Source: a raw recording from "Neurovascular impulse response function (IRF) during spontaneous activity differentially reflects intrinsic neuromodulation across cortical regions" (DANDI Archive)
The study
The authors image the dorsal cortex of awake, head-fixed mice through a wide-field microscope during spontaneous activity, recording neuronal calcium, a neuromodulator (norepinephrine or acetylcholine) and hemoglobin together, with pupil, whisking and body movement, to study how neuronal activity relates to blood vessels across arousal and cortical regions.

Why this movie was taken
It is one of many such runs, not chosen for its content, so it may be uneventful. Female Thy1-jRGECO1a mouse with GRAB-NE, no stimulus. Four simultaneous panels of one hemisphere (front up, midline left; possibly rotated or mirrored), brighter meaning more, left to right: calcium (jRGECO1a dF/F), norepinephrine (GRAB-NE dF/F), total hemoglobin change (blood volume), deoxyhemoglobin change. Single cells are not resolved. 188 frames, 0 to 37.4 s, each averaging two 10 Hz frames (0.2 s); smoothed, fixed contrast per panel, masked; scale not recorded; no motion or bleaching correction for this clip. Vessel outlines or dimming in panels 1-2 can be artefacts. Pupil (run median 0.28 of eye diameter) was 0.19-0.23 until about 19.5 s, peaked at 0.37 at 24-25.5 s, then was 0.22-0.27 after 27 s; whisking was 0.33-0.37 at 18-25.5 s (median 0.26).

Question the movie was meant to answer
How do calcium, norepinephrine and hemoglobin signals vary over time and across the cortex, and does their relationship change with arousal?

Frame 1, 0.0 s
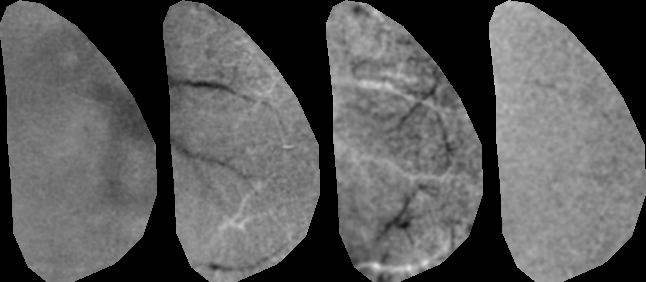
The dorsal cortex of this awake mouse is in a quiet, low-arousal state, with a pupil (0.19-0.23 of eye diameter) below its run median. Excitatory pyramidal neurons carrying Thy1-jRGECO1a report pooled spiking and dendritic calcium, while GRAB-NE reports norepinephrine, which in the cortex comes from locus coeruleus axons. Normally, active neurons and astrocytes relax arteriolar smooth muscle, so blood volume rises within about a second or two and incoming oxygenated blood washes out deoxyhemoglobin. Norepinephrine can instead constrict vessels, so arousal may change how blood follows neurons; this run tests that using spontaneous activity alone.

Calcium is now near baseline over most of the hemisphere and lower in an anterolateral band, probably sensorimotor cortex in a brief lull. Norepinephrine shows no regional surge; the vessel outlines in its panel run opposite to those in the hemoglobin panel, as expected if blood absorbs the sensor's light. Total hemoglobin is low along branching lateral vessels, probably pial arteries with reduced caliber, and higher along trunks running to the midline, probably veins draining toward the sagittal sinus. Deoxyhemoglobin is nearly uniform, so no region shows a strong oxygenation response. One frame cannot show whether these vessels are constricting or recovering.

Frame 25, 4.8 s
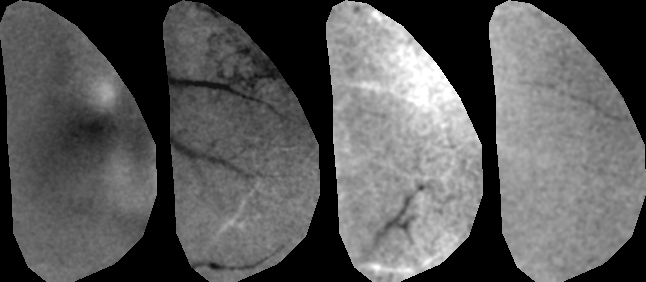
Excitatory neurons in this still-quiet cortex fire in brief local bursts that begin and end within about a second. An anterolateral trough at 0.4-1.0 s gives way to a small focus just in front of it, which flashes between 2.4 and 3.0 s. The lateral edge fires strongly at 3.2 s and the front weakly; the anterolateral focus fires again at 3.8 s as the lateral patch drops below baseline, and is active once more at 4.8 s.

Arteries first narrow everywhere: total hemoglobin falls to a low at 1.2 s, lateral branches darken, and deoxyhemoglobin and its trunks peak at 1.4-1.6 s before inflow recovers by 1.8 s. Blood then rises in anterolateral cortex from about 4.0 s and is high there by 4.6-4.8 s, hiding the dark branches. It lies over the neurons that fired at 2.6-3.8 s, so arteriolar dilation by local activity fits well. The trunks brighten in deoxyhemoglobin again at 4.0 s, supporting their identity as veins, and the anterior one turns darker at 4.8 s, perhaps as oxygenated blood arrives.

The GRAB-NE dimming over the same area mirrors the blood, so absorption explains it better than norepinephrine loss. The pupil stays small, consistent with no arousal surge.

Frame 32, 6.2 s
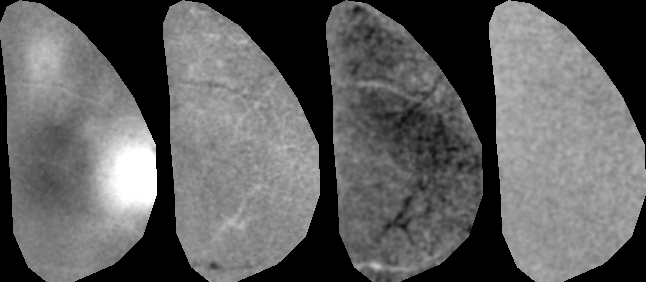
The anterolateral blood volume surge reverses in just over a second, as arteriolar smooth muscle probably regains tone. Total hemoglobin fades there from 5.0 s and falls to its lowest in mid-lateral cortex by 6.2 s, where the narrow dark branches, probably arterial, reappear. The anterior vein stays dark in deoxyhemoglobin until about 5.6 s, then blends into its surroundings, as if a pulse of oxygenated blood were draining away.

Neurons do not simply fall silent. The anterolateral focus peaks at 5.2 s and persists weakly to 6.0 s, beside a band of low calcium that may have contributed to the later blood loss; slow spontaneous vasomotion is an alternative. At 6.2 s excitatory neurons at the lateral edge fire together strongly, with weaker frontal activity, and the earlier focus fades. That burst is too new to have changed local blood.

GRAB-NE brightens slightly as blood leaves, again suggesting less absorption rather than norepinephrine release, and the pupil remains small.

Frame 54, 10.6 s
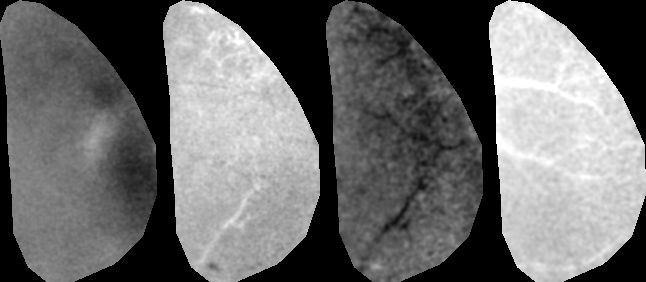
Pial arteries narrow to a low at 6.6 s, let more blood into the lateral cortex, then narrow again while the animal stays quiet. The strong lateral burst at 6.2 s collapses below baseline by 6.6 s. Total hemoglobin rises from 6.8 s, first anterolaterally, and is high along much of the lateral cortex at 7.4 s, a delay consistent with neurovascular dilation, though the response spreads beyond the burst. It fades by 8.2 s, and by 10.4-10.6 s dark arterial branches stand out, probably as smooth muscle regains tone.

Excitatory activity stays patchy. A deep anterolateral trough at 7.6-8.0 s forms while blood is still raised, so absorption may deepen it. Another at 9.6-10.4 s gives way to a small focus beside a lateral trough at 10.6 s. Blood is low during these later troughs, so added absorption cannot explain them; withdrawn synaptic drive is likelier.

Deoxyhemoglobin and its veins brighten cortex-wide at 6.8-7.0 and 10.6 s, each 0.2-0.4 s after a low in blood volume, as if reduced inflow left oxygen-poor blood that the next inflow clears. Steps so fast and uniform may also be partly optical. GRAB-NE also brightens broadly at 10.6 s, but low blood volume and a small pupil make norepinephrine release uncertain.

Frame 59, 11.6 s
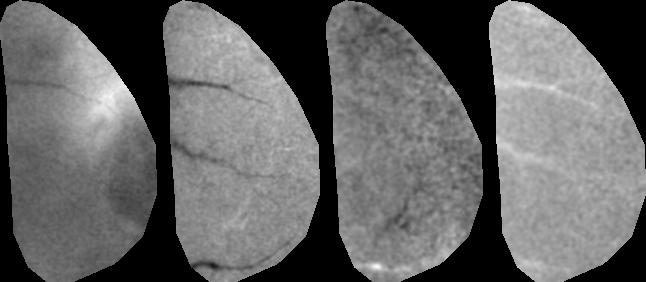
Blood returns across the cortex before a strong anterolateral burst, so that burst cannot have caused it. Total hemoglobin climbs from 10.6 to 11.2 s and the narrowed arterial branches fade, except for part of the posterolateral one. Arterial smooth muscle is probably relaxing. Deoxyhemoglobin stays high at 10.8 s, then falls cortex-wide through 11.6 s, as if fresher blood were washing it out. The small 10.6 s focus hardly explains so broad a change; vasomotion or a slow systemic pressure swing is likelier.

Excitatory activity shifts quickly between neighbouring areas. An anterolateral focus forms by 11.0-11.2 s, the lateral patch fires at 11.4 s as the focus weakens, and by 11.6 s a strong anterolateral burst reaches frontal cortex while the lateral patch falls silent. Reciprocal inhibition or alternating thalamic drive could produce this.

GRAB-NE's broad brightness drops within 0.2 s, probably too fast for norepinephrine clearance and sensor unbinding. Veins darken in its panel and more faintly over calcium, pointing to an optical or blood effect.

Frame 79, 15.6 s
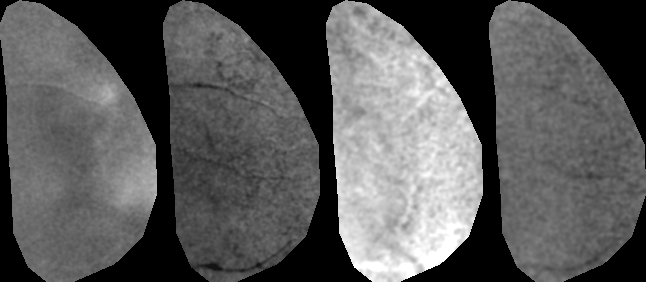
Lateral and posterior arteries stay narrowed for about two more seconds, then dilate in the broadest blood surge so far. Blood rises early only in anterolateral cortex, from 12.2 s, less than a second after the 11.6 s burst there, a good neurovascular match. Elsewhere dark lateral branches deepen through 13.6 s, deoxyhemoglobin peaks cortex-wide at 14.2-14.4 s, and by 15.6 s total hemoglobin is high everywhere, especially posterolaterally, while deoxyhemoglobin has dropped. This opposed pairing fits fresh arterial blood outpacing oxygen use. Anterolateral branches brighten first, by 14.2 s; the posterolateral artery recovers later.

Excitatory firing moves before it falls silent. The 11.6 s burst shrinks by 12.2 s, the lateral edge fires at 12.4-13.2 s, and a deep anterolateral trough holds from 13.2 to 14.6 s, probably a synchronized silent period. Low calcium touches the lateral edge at 13.6-13.8 s and again at 14.8-15.2 s, beside a small posteromedial focus, before lateral firing and a small anterolateral focus return by 15.6 s. The surge's breadth suggests a shared vasomotor or neuromodulatory drive.

GRAB-NE dims broadly by 15.6 s. Absorption probably contributes, but dimming is strongest medially where blood rises less, so falling norepinephrine, which would favor dilation, remains possible.

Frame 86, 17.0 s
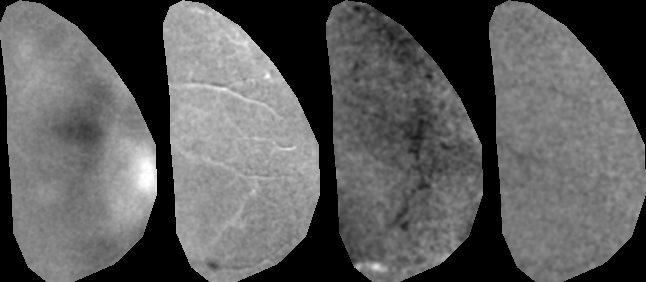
The large blood surge now collapses in about a second, as arterial smooth muscle probably regains tone. Total hemoglobin slips from 16.0 s, falls first in anterolateral and frontal cortex, and by 17.0 s is low nearly everywhere, with lateral arterial branches dark again. The veins turn dark in deoxyhemoglobin from 15.8 to 16.6 s, as the surge's oxygen-rich blood probably drains, then fade as deoxyhemoglobin rises cortex-wide.

Excitatory neurons fire strongly during the blood loss. Activity lights an anterolateral-to-lateral strip at 16.4 s, reaches frontal cortex at 16.6 s, then shifts back to the lateral patch by 17.0 s, skirting a persistent quiet focus. This may be a travelling wave or sequential thalamic drive. Blood was already falling, so this burst did not start the constriction; delayed effects of the earlier silence or vasomotion are likelier.

GRAB-NE rises broadly. Less absorption probably contributes, but brightening veins, with no matching blood loss in them, suggest imperfect optical correction. Norepinephrine release preceding arousal remains possible, though the pupil is still small.

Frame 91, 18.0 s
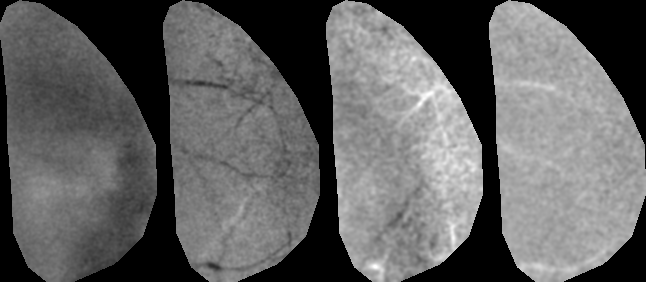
The anterolateral pial artery now dilates first and its territory refills, while the posterolateral artery stays narrow. Total hemoglobin is still low at 17.4 s; the anterolateral branches begin brightening at 17.6 s, and by 18.0 s they stand out against blood-rich lateral cortex. This starts about a second after the 16.4-17.2 s firing along the same strip, so neurovascular dilation fits better here than before earlier surges. Rising whisking could add a shared drive, but the dilation begins slightly before 18 s.

Excitatory activity leaves the lateral edge, passes through a lateral focus at 17.4 s to posteromedial cortex at 17.6-17.8 s, then weakens as lateral and frontal calcium falls.

Deoxyhemoglobin and its veins peak at 17.6-17.8 s, probably oxygen-depleted blood from the low-flow period, and ease as blood returns.

In GRAB-NE the anterior vein flips from bright to dark as its deoxyhemoglobin rises, so its earlier brightening probably reflected oxygenation. Broad dimming at 18.0 s gives no evidence of norepinephrine release, though absorption could mask some.

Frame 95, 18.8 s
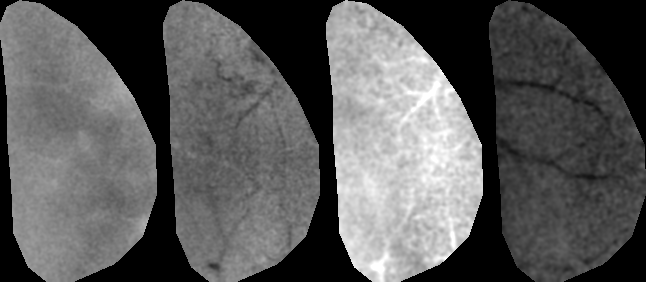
The arterial dilation spreads from the anterolateral branches across the hemisphere, and fresh blood now flushes the cortex. Total hemoglobin climbs through 18.6 s, the narrowed posterolateral artery gives way to bright branches, and medial cortex fills last, as the anterolateral artery eases slightly by 18.8 s. Deoxyhemoglobin falls steeply everywhere, so oxygen delivery outpaces use. The veins lose their contrast by 18.4 s and then turn dark; in the posterior one this starts laterally at 18.6 s and reaches the midline by 18.8 s, as expected if oxygen-rich blood drains from tissue toward the sagittal sinus.

Excitatory activity peaks posteromedially at 18.4 s, with a brief posterolateral-edge focus at 18.4-18.6 s, then evens out as lateral and frontal calcium recovers. With whisking raised, this may be an early shift toward arousal. The 16.4-17.8 s firing probably helped start the dilation, but its breadth suggests an added shared drive.

GRAB-NE dims, and its dark veins fade as they become oxygenated. It dims less than in the 15.6 s surge (to about -1.6% rather than -2.4%), although blood rises as far, so a small norepinephrine rise may already be offsetting absorption.

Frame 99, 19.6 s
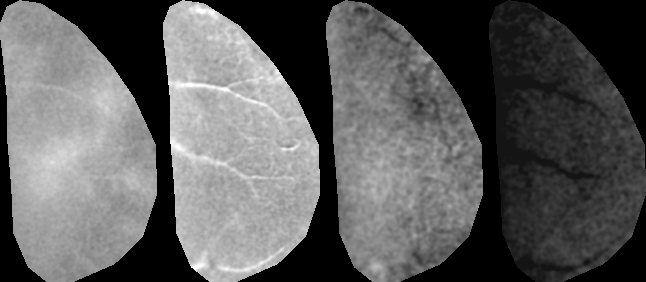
The cortex is probably entering arousal, and the dilated arteries are already narrowing. Total hemoglobin declines from 19.0 s, the anterolateral arterial branches lose their contrast by 19.4-19.6 s, and their territory is the most blood-poor by 19.6 s while medial cortex keeps more. Smooth muscle is probably regaining tone. Deoxyhemoglobin eases up slightly at 19.2-19.4 s but then drops sharply, especially medially, unlike its rise during the 17 s collapse. Oxygen-rich blood may still be washing through, although so abrupt a drop could be partly optical.

Excitatory neurons fire in a posteromedial band that peaks at 19.2 s. Activity then shifts to the lateral edge at 19.4 s and returns posteromedially at 19.6 s, with an anterolateral strip.

GRAB-NE brightens in steps and jumps broadly at 19.6 s to 1.2%, far above its level at similar blood volume earlier, as the pupil starts to enlarge and whisking is raised, so norepinephrine release is now plausible. Brightening veins and the simultaneous deoxyhemoglobin drop mean part of the jump may be optical. Constriction began before the jump, so it cannot be credited to it, though a smaller, earlier release could have contributed.

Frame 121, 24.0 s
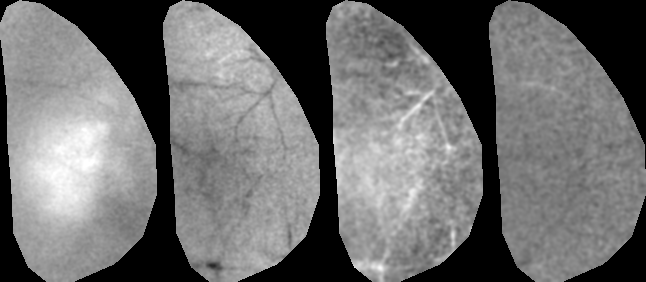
The cortex enters arousal in two steps, and neuronal activity becomes sustained rather than flickering. Excitatory neurons fire in a broad posteromedial-to-anterolateral burst that peaks at 20.0 s, calms by 21.0 s into small lateral foci and leaves an anterolateral trough at 21.8 s. From 22.2-22.4 s posteromedial neurons fire strongly and still do at 24.0 s, as the pupil peaks. Movement or arousal may drive this, perhaps through hindlimb or parietal cortex. Rising blood would dim the signal, so absorption cannot explain it.

Blood volume is lowest at 20.0 s, during the first burst. The anterolateral artery dilates from 20.6-21.0 s, a neurovascular delay after that burst, and posteromedial blood climbs from about 22.8 s over the second active territory, another match in place and time. Frontal cortex stays blood-poor, possibly through norepinephrine-driven constriction.

GRAB-NE stays raised through 23.4 s, about 1-2% above its quiet level at the same blood volume, so absorption cannot explain the rise and sustained norepinephrine release is likely, though not proven. By 24.0 s it dims most where blood rises. Deoxyhemoglobin drops of about 0.2 s, strongest medially, recur at 22.0 and 23.2 s; they are too brief for oxygen washout, so the 19.6 s drop was probably mainly optical or motion-related.

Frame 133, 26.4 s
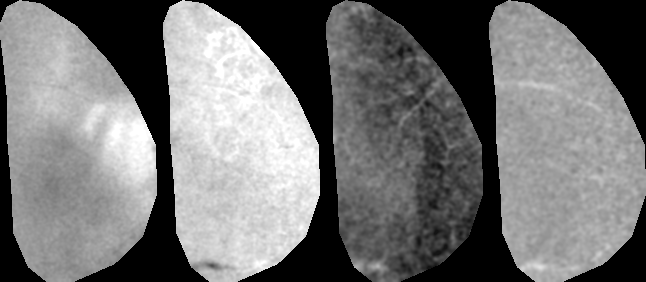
Arousal is ending, and the posteromedial cortex shows the clearest neurovascular match so far. Excitatory neurons there fire through 24.6 s, last at the anterolateral end, and quiet sharply by 25.0 s, just as total hemoglobin peaks over the same territory and its supplying arterial branches brighten. Active neurons probably relaxed smooth muscle locally, while posterolateral and frontal cortex gained little blood. The posterior vein darkens in deoxyhemoglobin by 25.2-25.6 s, as if the extra oxygenated blood were draining.

The dilation then reverses. Blood falls nearly everywhere by 26.4 s, lowest laterally, and deoxyhemoglobin rises. Lost neuronal drive may explain the medial decline, but so broad a fall suggests delayed norepinephrine-driven constriction or vasomotion. Posteromedial calcium drops into a trough while lateral neurons fire from 26.0 s, strongly at 26.2-26.4 s with two narrow strips, possibly whisker-related cortex.

GRAB-NE brightens strongly from 26.0 s, after the pupil peak, reaching 2.5%. Departing blood probably explains about half of this rise. The rest, and a level above that of any equally blood-poor moment in the quiet period, suggest that norepinephrine is still raised.

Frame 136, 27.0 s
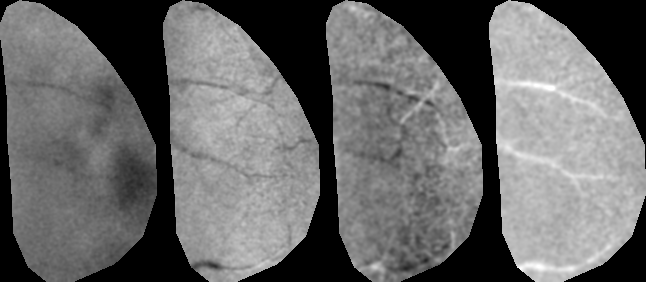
As arousal subsides (the pupil settles to 0.22-0.27), excitatory neurons return to brief bursts followed by silence. The two narrow strips go quiet first, by 26.6 s, leaving a compact lateral focus that collapses by 26.8 s. The same order appears in the troughs, anterolateral by 26.8 s and lateral by 27.0 s, probably a synchronized silent period with recurrent inhibition or lost thalamic drive.

Blood starts to return at 26.8 s. By 27.0 s the anterolateral and lateral arterial branches stand out as they dilate, while posterolateral cortex lags. This follows the 26.0-26.6 s firing closely enough for neurovascular dilation, but frontal and medial refilling suggests a shared vasomotor drive too.

Deoxyhemoglobin rises and both veins brighten, probably draining oxygen-depleted blood from the low-flow period. The veins' simultaneous darkening in total hemoglobin may reflect imperfect separation of oxygenation from volume.

GRAB-NE falls broadly by 27.0 s and its veins darken as blood returns, so part of the 26.0 s brightening was reduced absorption. It still stays about 1% above its quiet level for this blood volume, as expected if norepinephrine is declining rather than already gone.

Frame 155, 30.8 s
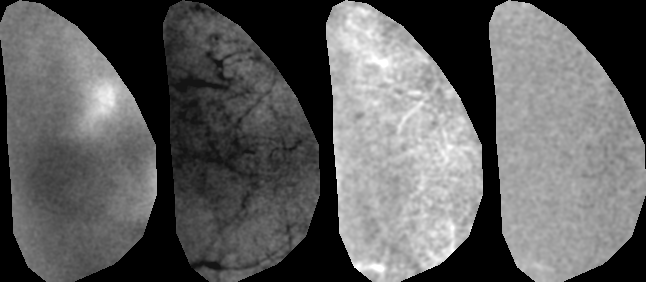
Arteries narrow once more and then open into another hemisphere-wide blood surge, resembling the one at 15.6 s, with the pupil small again. The 27.0 s dilation peaks around 27.2-27.4 s, then total hemoglobin falls through 28.6 s while deoxyhemoglobin and both veins brighten, consistent with reduced inflow. By 29.2-29.6 s the anterolateral and lateral arterial branches widen, and after a brief dip at 30.0 s blood fills all regions by 30.6-30.8 s. Deoxyhemoglobin stays raised until 30.4 s before falling, so oxygen-rich blood probably washes through late.

Excitatory firing moves from posterolateral cortex (27.6 s) to a narrow lateral strip (28.2 s), then to lateral and frontal foci, with the lateral one firing on from 28.6 to 29.4 s. It could have helped start the dilation, but anterolateral neurons are in a deep trough as their artery opens, so shared vasomotor drive is likely. Frontal and lateral firing at 29.8-30.0 s could have fed the later rise; the anterolateral burst from 30.6 s comes too late to have caused the surge.

GRAB-NE dims deeply, most medially. Vessel-shaped darkening indicates absorption, but falling norepinephrine after arousal could also contribute and permit dilation.

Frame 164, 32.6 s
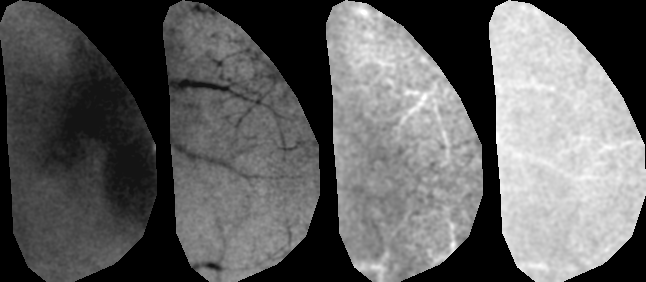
Anterolateral excitatory neurons fire two strong bursts, and their artery opens about a second later while the rest of the cortex is still losing blood, one of the closer neurovascular matches so far. Calcium peaks anterolaterally at 31.2 s, dips as a posterolateral patch fires at 31.4 s, and surges again at 31.6 s. By 32.0 s activity has split into frontomedial and lateral zones. Anterolateral and lateral troughs form at 32.4 s, deepening and spreading by 32.6 s, probably a synchronized silent period.

The 30.8 s surge drains through 31.8 s as arteries probably regain tone. The anterolateral territory then refills from 32.0 s and its branches brighten from 32.4 s, dilating locally even as their neurons go quiet, consistent with a delayed response; by 32.6 s other regions begin to follow.

Faintly dark veins at 31.2-31.6 s probably carry the surge's oxygenated blood. Deoxyhemoglobin then rises, brightening a lateral tributary before the trunks, as if oxygen-poor blood were draining medially; the abrupt cortex-wide step may be partly optical.

GRAB-NE brightens as blood leaves, and its veins darken with deoxygenation, so absorption explains much and norepinephrine release remains unproven.

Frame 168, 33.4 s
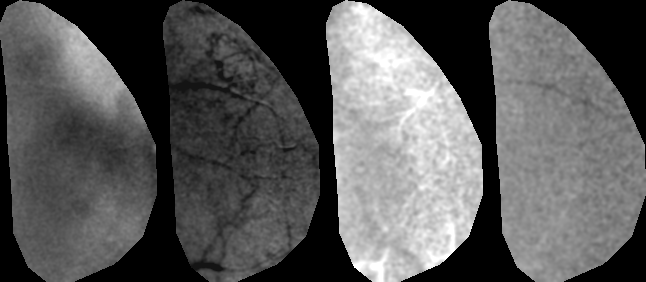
The local anterolateral dilation grows into another broad blood surge, so the close neurovascular match at 32.6 s now looks like the leading edge of a wider event. The anterolateral arterial branches are brightest around 33.0-33.2 s, frontal and lateral cortex fill around them, and medial cortex lags. Frontomedial and lateral firing at 32.0 s could have contributed, but the breadth suggests shared vasomotor drive too. Deoxyhemoglobin falls steadily everywhere; the anterior vein darkens by 33.4 s, first laterally, while the posterior one only loses contrast. Oxygen-rich blood is probably draining first from the earliest-dilating territory.

Excitatory neurons leave their silent period unevenly. The anterolateral trough shrinks to a more posteromedial focus, the lateral edge recovers abruptly by 33.2 s, and frontolateral neurons burst at 33.4 s, too late to have caused the surge.

GRAB-NE dims progressively and the dilated arteries appear dark in it, favouring absorption, though a fall in norepinephrine remains possible.

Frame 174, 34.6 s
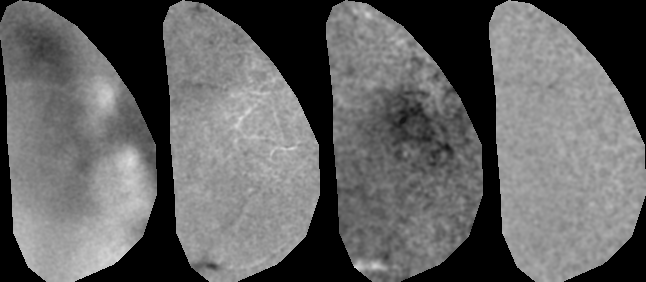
The 33.4 s blood surge drains away starting where it began. Anterolateral arterial branches fade by 33.8 s and turn dark by 34.2 s as smooth muscle probably regains tone, while the posterolateral artery stays bright until about 34.2 s and frontal cortex empties later. By 34.6 s blood is low nearly everywhere, and lowest over the anterolateral focus where excitatory neurons were quiet from 33.4 to 34.2 s. Lost neuronal drive may therefore have deepened the constriction there, though the wider fall suggests vasomotion. The trough persists as blood falls, so absorption cannot explain it.

Around this quiet focus, firing shifts from the lateral edge (33.6 s) to an anterolateral focus and lateral patch, then surges frontolaterally at 34.2 s. By 34.6 s it favours lateral and posterior cortex, with a frontomedial trough.

Both veins darken in deoxyhemoglobin by 33.8 s, then fade as background deoxyhemoglobin rises, probably the surge's oxygenated blood draining. GRAB-NE brightens as blood leaves, with the narrowed arteries appearing as bright lines, so reduced absorption again explains much of it.

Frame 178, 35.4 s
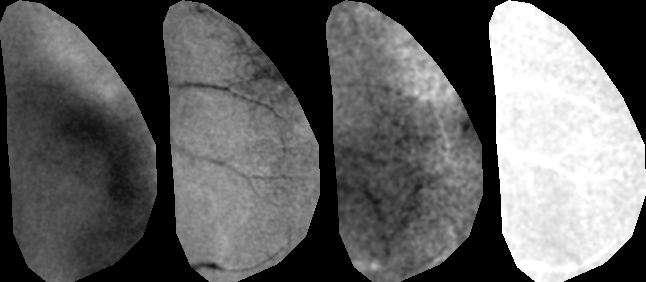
Excitatory neurons in the lateral cortex fire one strong burst, then fall silent from the inside out. By 34.8 s the patch is a bright ring around a dimmer core, probably activity spreading outward while inhibition quiets the cells that fired first. A narrow medial strip outlasts the lateral edge, fading by 35.2 s, and by 35.4 s one silent arc joins the lateral and anterolateral cortex. Calcium also dims broadly, which may be partly optical, but the arc is too local for that.

Blood reaches its anterolateral low at 34.8-35.0 s, then refills frontolaterally from 35.0 s, about a second after the 34.2 s burst there, a good neurovascular match. A lateral arterial branch brightens by 35.4 s, while posterior branches stay narrowed.

Deoxyhemoglobin climbs steeply and both veins brighten, consistent with oxygen depletion during low flow, though so abrupt a rise may be partly optical. In GRAB-NE, bright arteries vanish, veins darken, and frontolateral cortex dims as blood returns, so absorption again explains the pattern.

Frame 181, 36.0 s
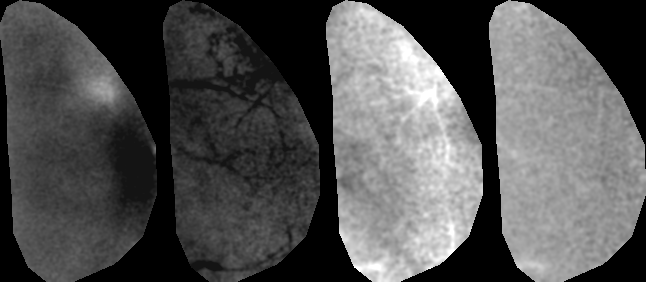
Arteries open into another broad blood surge, so the frontolateral refilling at 35.4 s was its leading edge rather than a purely local neurovascular response. The anterolateral arterial branches dilate from 35.6 s into a bright branching tree by 36.0 s, a posterolateral segment follows, and the narrowed posterior branches vanish as blood fills in, with posteromedial cortex lagging. Lateral neurons are silent as their territory fills, so shared vasomotor drive probably adds to the earlier frontolateral firing.

Deoxyhemoglobin falls cortex-wide. The veins hold oxygen-poor blood at 35.6 s, then nearly blend in by 36.0 s, consistent with fresh inflow washing them out, though the first abrupt step may be partly optical.

Excitatory neurons fire in a compact anterolateral focus at 35.6-35.8 s, beside the dilating artery but too late to have started it. The lateral silent zone deepens; it predates the blood rise, though absorption may exaggerate it.

GRAB-NE dims sharply, darkest along the dilated arteries and frontolateral cortex, favouring absorption; falling norepinephrine remains possible.

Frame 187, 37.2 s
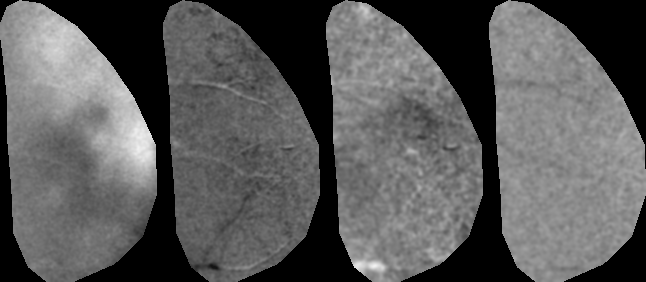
The 36.0 s blood surge collapses just as excitatory firing swaps places across the lateral cortex. The anterolateral focus peaks at 36.2 s, then bends around a quiet spot that grows into a deep trough by 36.8-37.0 s. Meanwhile the silent lateral patch recovers and fires strongly, alongside a frontal focus. By 37.2 s activity spans frontolateral cortex and the trough is breaking up, perhaps through rebound or alternating thalamic drive.

Blood falls from 36.4 s, holds briefly at 36.6-36.8 s and drops again; the anterolateral arterial tree stays bright to 36.6 s, fades at 36.8 s and is gone by 37.0 s, leaving its territory the most blood-poor by 37.2 s, while a posterior branch dilates briefly around 36.6-36.8 s. Blood therefore falls within a second of the 36.2 s burst, opposite to simple neurovascular dilation; vasomotion or delayed effects of earlier silence are likelier.

Both veins darken in deoxyhemoglobin from 36.4 s, probably draining the surge's oxygenated blood. GRAB-NE brightens as blood leaves, and its veins turn bright, so reduced absorption again limits any claim of norepinephrine release.

